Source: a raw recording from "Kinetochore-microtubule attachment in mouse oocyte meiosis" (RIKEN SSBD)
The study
The authors ask how the stability of attachments between kinetochores and spindle microtubules is regulated over time in mouse oocytes during meiosis I, and whether it is related to the stretching of bivalents (paired homologous chromosomes).

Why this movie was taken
It is one of several similar recordings collected to follow kinetochores in living oocytes; the folder name says the first 5 h of meiosis I. The stage at the first frame is not recorded, and no treatment is stated. "Nuf" in the file name is not explained. Left panel: fluorescence, with Hec1-mEGFP (outer kinetochore) in green and tdTomato-CENP-C (inner kinetochore) in magenta, as a maximum projection of 17 planes 1.5 µm apart, so depth is lost. Right panel: transmitted light, middle plane only. Field 27 µm, 0.060 µm per pixel. 15 frames about 19.5 min apart, 0 to 272.7 min; 3 are missing and black. Images are smoothed, gamma 0.8, with one fixed contrast per channel, so a weak channel can show mostly background. Bleaching is uncorrected. Jumps of the whole field are probably the microscope re-centring. The recording was not chosen for what it shows and may be uneventful.

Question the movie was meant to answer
Where are the outer and inner kinetochore markers during the early hours of meiosis I, and do their arrangement and relative positions change over time?

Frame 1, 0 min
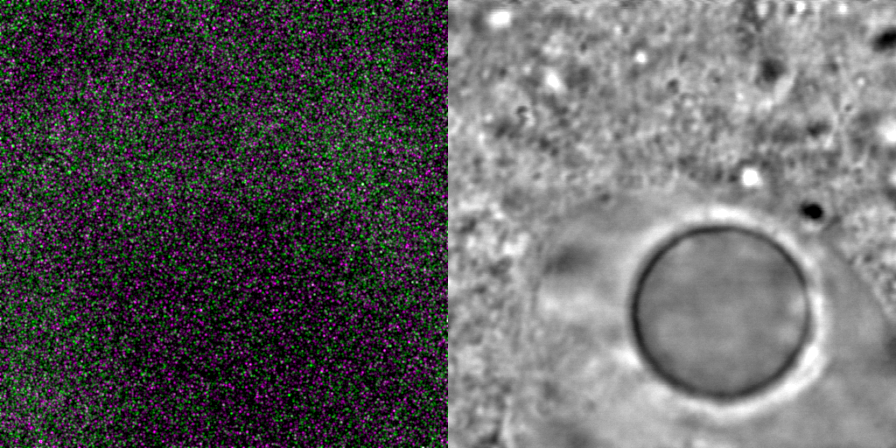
This oocyte is still in prophase I, before the spindle exists. Its nucleus, the germinal vesicle, is intact: a smooth, granule-free area at least 20 µm wide, bounded from the granular cytoplasm and holding one round nucleolus 10-11 µm across. The bivalents inside it are not resolved in transmitted light.

In mouse oocytes generally, a rise in Cdk1 activity breaks down the nuclear envelope and disperses the nucleolus. Microtubules then assemble around the condensed bivalents, build a bipolar spindle without centrioles, and capture the kinetochores, whose pulling stretches each bivalent. CENP-C sits at the inner kinetochore, on centromeric chromatin. Hec1, part of the Ndc80 complex, is the outer component that binds microtubules. The experiment follows both, since their positions report how homologous kinetochores become arranged and pulled apart, and the study asks how attachment stability changes over that time.

Neither marker forms distinguishable structures here. Sister oocytes of the same experiment, also with intact nuclei, show bright CENP-C spots in the nucleus and Hec1-mEGFP along cytoplasmic filaments, presumably microtubules. This oocyte therefore probably carries very little tagged protein. The faint diffuse signal is weaker over the nucleus in both channels, so it looks like shared cytoplasmic background, probably autofluorescence, and does not show Hec1 being kept out of the nucleus.

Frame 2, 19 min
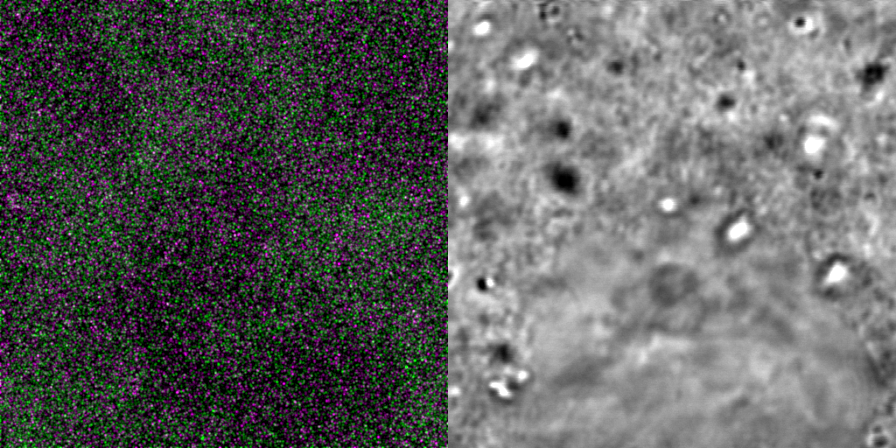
The oocyte has most likely begun germinal vesicle breakdown and so resumed meiosis. The large nucleolus is gone, leaving a faint round body about 3 µm across with fainter dark patches beside it, perhaps a nucleolar remnant among condensing chromosomes. The nuclear edge has blurred over much of its length, although a smooth line still bounds one side, so the envelope may be only partly dismantled. Rising Cdk1 activity would explain this: phosphorylation of lamins and nuclear pore proteins takes the envelope apart, and phosphorylation of nucleolar proteins probably dissolves the nucleolus. A halt in transcription is an unlikely trigger, since fully grown oocytes that can mature are already mostly transcriptionally quiescent [PMC8082495]. A focus shift in this single plane could hide part of such a large body, but two sister oocytes also lose the nucleolus between consecutive images, with condensed chromosomes appearing in its place.

The former nuclear area still largely excludes granules, so organelles have not yet invaded it. Diffuse signal remains somewhat weaker there in both channels, and neither marker forms spots. Kinetochore assembly and microtubule capture therefore cannot be judged yet.

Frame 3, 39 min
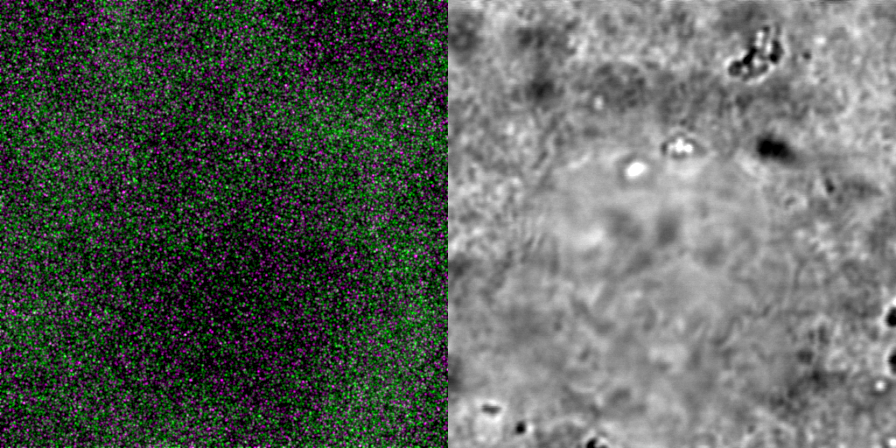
The oocyte now looks past nuclear breakdown, with its chromosomes probably gathering in what is left of the nuclear area. The granule-poor zone has narrowed to about 15 µm, from at least 20 µm across the intact nucleus, so cytoplasm has probably closed in, although a different level through the zone could also look smaller. The round body has gone, and several blurred dark patches, each about 1.5-2 µm across, lie loosely grouped inside. They are most likely condensed bivalents, alone or clumped: in a sister oocyte similar faint patches lie where CENP-C signal marks the condensed chromosomes. This single plane cannot exclude nucleolar fragments. The zone has a ragged border with wavy streaks, perhaps folded envelope or membrane remnants. No spindle outline is visible.

The diffuse signal is stronger around this zone and weaker inside it, in the CENP-C channel as well as the Hec1 channel. Soluble protein should mix within minutes of envelope rupture, so a deficit shared by both channels fits background tied to organelles, perhaps including mitochondrial autofluorescence. Neither Hec1 nor CENP-C forms kinetochore spots, so attachment and bivalent stretching remain unreadable.

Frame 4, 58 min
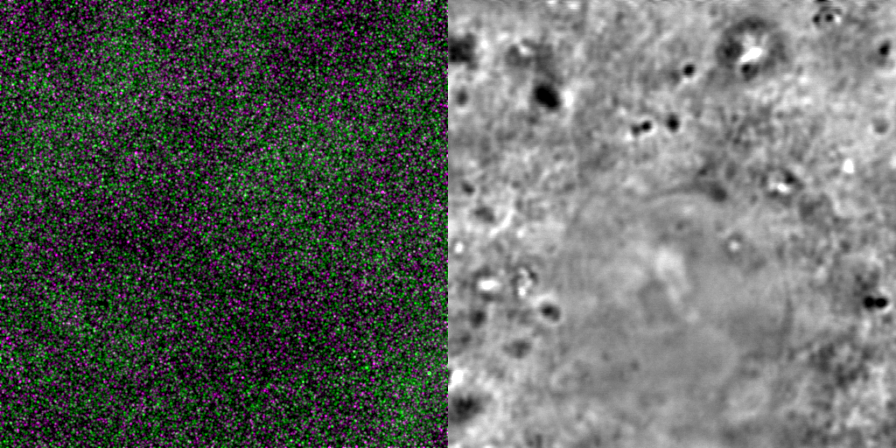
The oocyte still keeps a granule-poor zone about 13 µm across where its nucleus was, and the bivalents may be drawing together inside it. The loosely grouped dark patches are gone, and near the middle lies one irregular bright area 3-4 µm across with a darker patch beside it. This would fit chromosomes clumping as microtubules assemble around them, a known early step in mouse oocytes, but a focus change can invert transmitted-light contrast, so the gathering is only a guess.

Smooth, discontinuous arcs now border parts of the zone more clearly than the ragged edge seen before. They are probably envelope remnants or endoplasmic reticulum around the future spindle region, though a partly persisting envelope remains possible. Organelles stay outside, and no bipolar outline is visible.

Hec1-channel signal is still diffuse and slightly lower over this zone. With no Hec1 or CENP-C spots, kinetochore positions and bivalent stretching remain unreadable.

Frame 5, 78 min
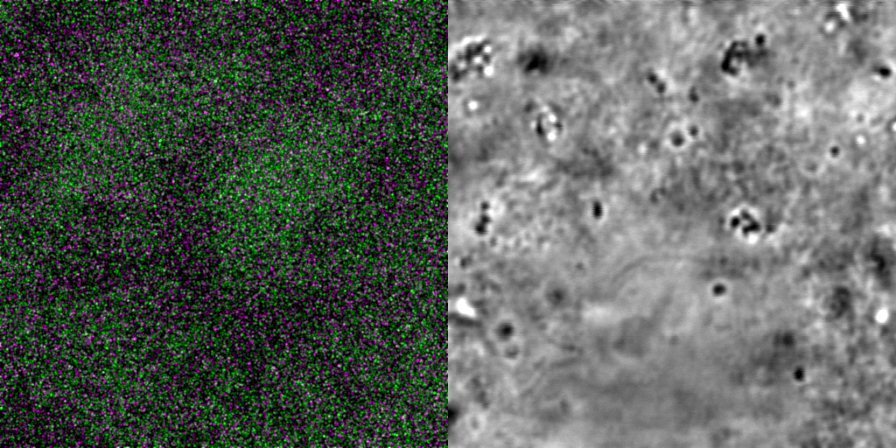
The oocyte is probably still reorganising its former nuclear region into a spindle region, but no spindle has become visible. The granule-poor zone persists. Its arcs are less continuous than before, but one thin smooth arc about 5 µm long still runs beside it, with fainter wavy streaks along one side, so membrane around the zone has not all gone. This would fit envelope or endoplasmic reticulum being rearranged as microtubules grow. The surrounding droplet layout is displaced by less than 1 µm, so sideways drift is not the reason, but a different focal level could look similar. A few dark droplets now lie at or just inside the zone's margin, so exclusion of organelles may be loosening there. The irregular bright area with its darker neighbour is less distinct, so this frame adds no support to my guess that the bivalents were clumping.

In the cytoplasm beside the zone, the diffuse Hec1-channel signal forms a stronger patch several micrometres across, and the CENP-C channel rises slightly in the same place. Its breadth, lack of spots and presence in both channels suit clustered organelles, perhaps autofluorescent mitochondria, better than kinetochores. Attachment and stretching remain unreadable.

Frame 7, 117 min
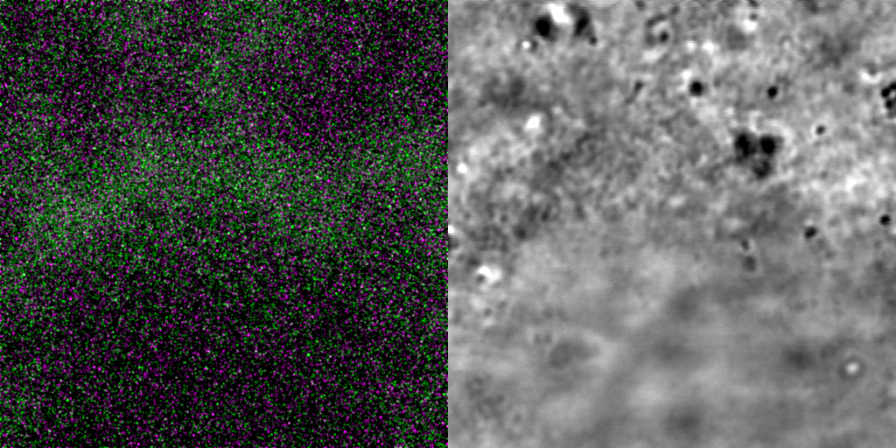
The oocyte probably now has a spindle region growing where its nucleus was, pushing organelles outward. The granule-poor zone, about 13 µm across earlier, now spans most of the field's width and runs out of view, with only a few small droplets in it. The wavy membrane streaks are gone. Microtubules filling this space would exclude large organelles, and about 1.5 h after likely envelope breakdown mouse oocytes usually have a microtubule mass or early bipolar spindle. In one sister oocyte a similarly wide, granule-poor area holds the chromosomes during these hours. Still, no poles or fibres are resolved here, and a shift in field or focal level could enlarge the zone. The wider clearing gives no support to my suggestion that organelle exclusion was loosening.

Several blurred dark patches lie inside, possibly out-of-focus bivalents, but they form no clear plate.

The diffuse Hec1-channel signal now forms a broad band along the zone's border, and the CENP-C channel carries the same band. In mouse oocytes mitochondria encircle the meiosis I spindle [PMC6959240], so their autofluorescence is a likely source, and the shared pattern argues against tagged Hec1. Neither marker forms kinetochore spots, leaving attachment and stretching unreadable.

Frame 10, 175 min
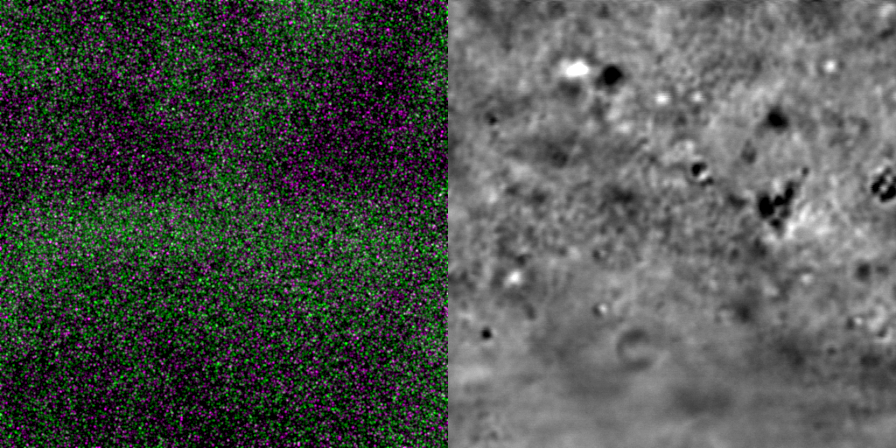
The oocyte probably still has its spindle region, but the frame shows no step that can be securely called spindle assembly. About 2.6 h after likely envelope breakdown, mouse oocytes generally have a bipolar or nearly bipolar spindle, with bivalents being stretched as attachments begin to stabilise. Here the granule-poor zone remains, and its border has moved about 3.5 µm, taking part of the zone out of view. The two most recognisable droplet clusters outside have moved by about the same distance in the same direction, so common drift of cell or field explains the change better than a shrinking or migrating spindle. Faint streaks run through the zone roughly parallel to its border. They could reflect aligned spindle fibres, but this is a guess, since no poles or chromosome plate are resolved. An open ring about 2.3 µm across lies inside the zone. It could be a defocused vesicle or a bivalent, since bivalents in sister oocytes can also appear as faint outlines in transmitted light.

The diffuse band still follows the zone's border in both channels and is now straighter, consistent with organelles, perhaps mitochondria, along the spindle's side. Neither Hec1 nor CENP-C forms spots, so attachment and stretching stay unreadable.

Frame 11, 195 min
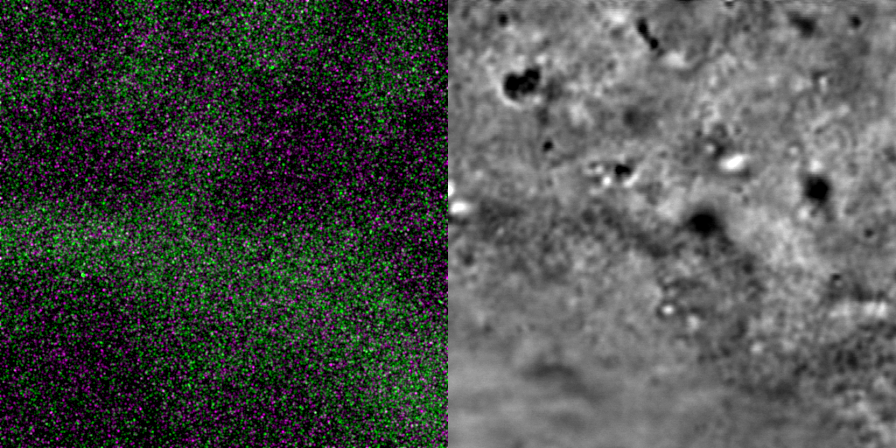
The oocyte probably keeps its spindle region and organelle sheath, and more of the sheath, bending around one side of the region, has come into view. The droplets outside have moved together by about 4 µm, and the organelle band has moved in the same direction, so drift of cell or field is the likely reason the bend now shows; growth or shortening of the spindle cannot be inferred. The diffuse Hec1-channel band curves with the border, the CENP-C channel shows the same curve, and in transmitted light both coincide with finely granular cytoplasm. That match strengthens the reading of clustered organelles, probably autofluorescent mitochondria, over kinetochore Hec1.

Within the granule-poor zone, faint streaks persist beside a blurred, curved dark patch about 3-4 µm long. It lies within about 1 µm of where the common drift would have carried the earlier open ring, so the two may be one body seen at different angles or depths. A bivalent or bivalent cluster could look like this, and so could a vesicle; no plate or pole settles it.

Neither Hec1 nor CENP-C forms spots, so kinetochore arrangement and bivalent stretching remain unreadable.

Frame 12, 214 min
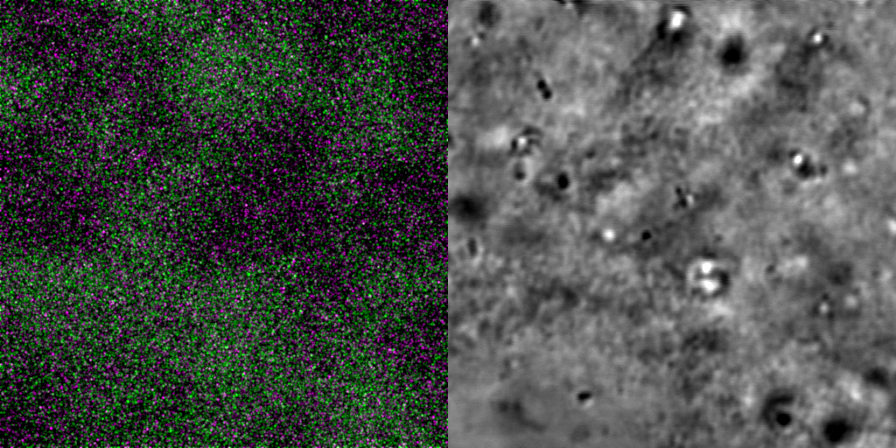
The oocyte's spindle region has largely left the view, so only a granule-poor corner of it, a little over 10 µm wide, remains beside fine-grained cytoplasm. The organelle layout has been displaced by nearly 4 µm with little change in pattern, and the blurred dark patch inside the corner has moved by a similar amount. Spindle region and surrounding organelles thus appear to have shifted together, as drift of the cell or field would do. About 3.3 h after likely envelope breakdown, mouse oocytes usually have a bipolar spindle and may be starting to move it toward the cortex, but nothing here shows it moving through the cytoplasm, and no shrinkage can be claimed. The dark patch's persistence fits a body held in the spindle region, yet it cannot be confirmed as chromosomes.

The diffuse Hec1-channel signal now shows the band together with several patches, including one well away from the spindle region. Because the pattern matches the previous one once displaced, these patches have mostly come further into view, and no spreading of organelles need be assumed. They suggest that the sheath is part of a wider network of clustered organelles, probably mitochondria.

Neither Hec1 nor CENP-C forms spots, leaving attachment and bivalent stretching unreadable.

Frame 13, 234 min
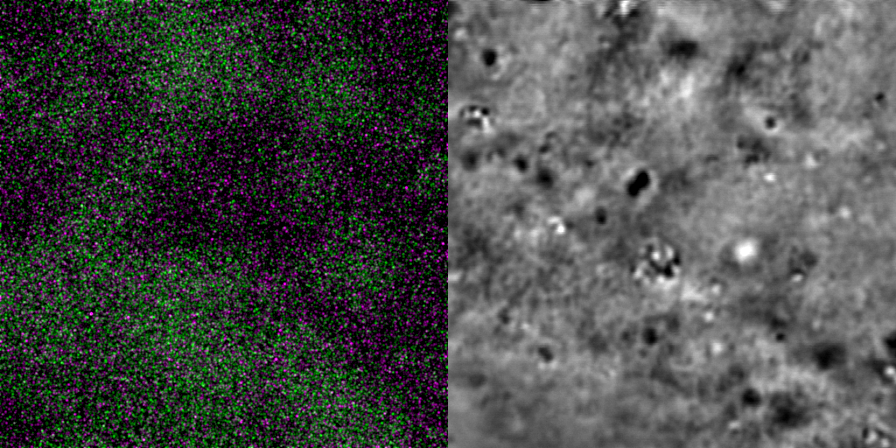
The oocyte's cytoplasm shifts as a block over this interval, while its internal organisation changes little. Droplets and organelle pattern have moved together by about 3 µm, as drift of the cell or field would do, and stirring need not be invoked. A dark pair about 2 µm long lies where this shift would carry an earlier small, cross-shaped cluster, and a granular cluster nearly 3 µm wide lies where it would carry the ring-like vesicle. Their changed looks fit small changes in depth or rotation. In mouse oocytes actin and myosin-driven vesicle motion does agitate the cytoplasm, but it has not visibly rearranged these bodies relative to one another.

The diffuse Hec1-channel signal still forms a broad belt beside the corner of the spindle region and separate patches farther away, with a weak area about 10 µm across between them, as a stable mitochondrial network would.

The granule-poor corner is about the same size but less distinct. Its blurred dark patch is barely visible, and the common shift would have taken it close to the edge of view, so nothing more can be said about whether it was chromosomes. Spindle migration is possible at about 3.6 h after likely envelope breakdown, but this movement is shared by the surrounding cytoplasm. Neither Hec1 nor CENP-C forms spots, so attachment and bivalent stretching remain unreadable.

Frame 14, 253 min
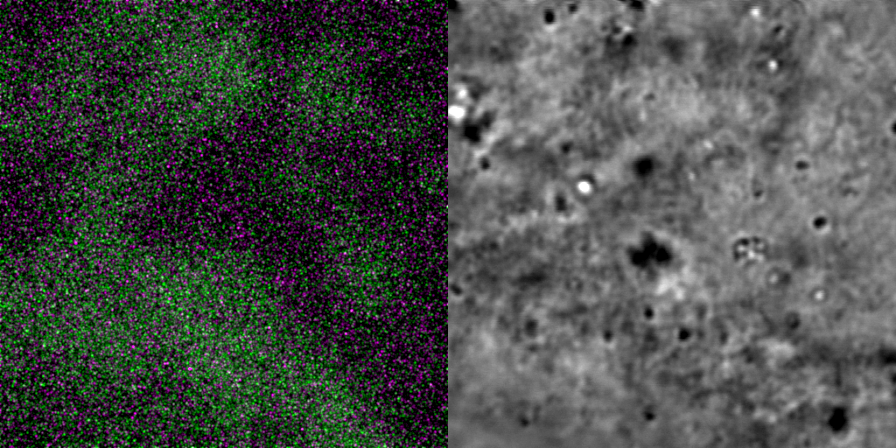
The oocyte's cytoplasm is nearly still over this interval, and no meiotic step is visible. Organelle pattern and droplet layout are displaced by well under 1 µm. Three large bodies in the weak area between the organelle patches probably stayed within about 1 µm of where they were and changed mainly in appearance. The granular cluster's place is now taken by a dark, three-lobed body about 2.7 µm wide, the bright spot's by a granular cluster about 2 µm across, and the dark pair's by a single blurred dot. Clustered vesicles or lipid droplets shifting in depth by a micrometre or so would look like this. Smaller droplets are harder to follow.

The lobed body resembles clumped chromosomes, but its probable origin as the granular cluster, and before that as the ring-like vesicle in the cytoplasm, argues against that. The Hec1-channel belt and patches keep their layout, as a stable mitochondrial network would, and the CENP-C channel carries the same pattern. Neither Hec1 nor CENP-C forms spots, so attachment and stretching stay unreadable.

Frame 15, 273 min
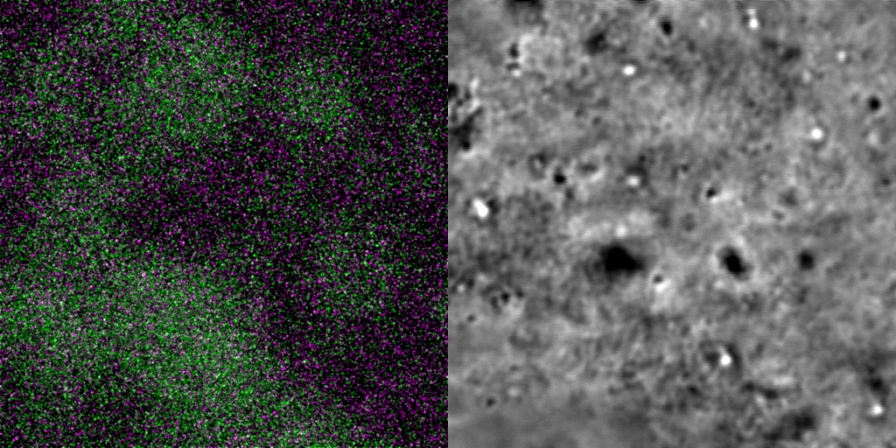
The oocyte shows no new meiotic step in this last interval, and its organelles keep their broad layout. Organelle pattern and droplets have drifted together by about 1 µm. The two largest bodies in the weak area moved roughly 1-2 µm in the same direction, while the third can no longer be identified with confidence. The granular cluster's counterpart is now a dark oval, just as another cluster earlier appeared to become the dark lobed body, itself now blurred and compact. That repeat supports vesicle or lipid-droplet clusters shifting in depth, and argues further against chromosomes.

The diffuse Hec1-channel patches persist, though the belt beside the spindle region is shorter and more compact, probably reflecting modest rearrangement or drift of organelles. A small granule-poor corner remains at the edge of view.

About 4.2 h after likely envelope breakdown, mouse oocytes generally have a bipolar spindle with stretched bivalents and stabilising attachments. Here neither Hec1 nor CENP-C ever formed spots, whereas sister oocytes of this experiment show both markers clearly. The absence most likely reflects little tagged protein in this oocyte, so the recording supports early nuclear breakdown but cannot answer the kinetochore question.

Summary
A mouse oocyte resumes meiosis when rising Cdk1 activity dismantles the nuclear envelope and nucleolus. In other work, microtubules then build a spindle around the bivalents, and Hec1 links them to kinetochores built on CENP-C chromatin. This oocyte began in prophase I, with an intact nucleus and a 10–11 µm nucleolus (0 min). By 19 min the large nucleolus had gone and much of the nuclear border had blurred, so nuclear breakdown had most likely begun. At 39 min the granule-poor zone had narrowed to about 15 µm and held dark patches, perhaps bivalents. Smooth arcs, probably envelope or endoplasmic reticulum, bordered it at 58 min; one remained at 78 min. The zone, the likely spindle region, spanned much of the field at 117–195 min, with organelles along its edge. From 117 to 195 min and again from 214 to 234 min, border and cytoplasm moved together by about 3–4 µm per available interval. A similar displacement of the organelle layout by 214 min left only a corner of the zone in view. Drift of cell or field explains this better than spindle migration. No spindle, chromosome plate or division was resolved, and no meiotic step could be securely identified after breakdown.

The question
The movie does not answer it. Neither Hec1 nor CENP-C formed distinguishable kinetochore spots in any available frame, so their arrangement, separation and change over time cannot be measured. Only diffuse signal was visible: weaker over the nucleus (0 min), banded beside the granule-poor zone (117–195 min), then patchy (214–273 min). Both channels share this pattern (correlation 0.73–0.91 after smoothing), so it is probably organelle background, perhaps with some bleed-through. Three sister oocytes show CENP-C on nuclear spots or chromosomes and Hec1-mEGFP on cytoplasmic filaments, with kinetochore spots after breakdown. The absence here therefore most likely reflects little or no tagged protein in this oocyte; later, the chromosomes may also have left the field. This is no evidence that kinetochores were absent or unattached. Frames at 97, 136 and 156 min are missing.

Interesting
1. The diffuse signal stayed low over the former nucleus after breakdown, followed finely granular cytoplasm (clearest at 195 min) and appeared in both channels. It could be mitochondrial autofluorescence; mitochondria are known to encircle the meiosis I spindle [PMC6959240]. Confidence: high that it is not kinetochore label, moderate for organelles, low for mitochondria. Test: image uninjected oocytes with the same settings, and add a mitochondrial dye.

2. The granule-poor zone outlasted nuclear breakdown by at least two hours, narrowing first (39 min) and widening later (117 min). Membranes, actin or growing microtubules might keep large organelles out. Confidence: moderate for persistence, low for the size changes and mechanism, because focus and field shifted. Test: label tubulin, actin and endoplasmic reticulum across the whole oocyte, then depolymerise microtubules or actin separately.

3. The large nucleolus disappeared within one 19 min interval, as in two sister oocytes, while smooth membrane-like arcs remained at 58 and 78 min. Nucleolar dissolution may be faster than membrane clearance. Confidence: moderate to high for nucleolar loss, low for the arcs' identity. Test: image a nucleolar protein, lamin and an endoplasmic reticulum marker every minute, with a nuclear-excluded dye to time envelope rupture.

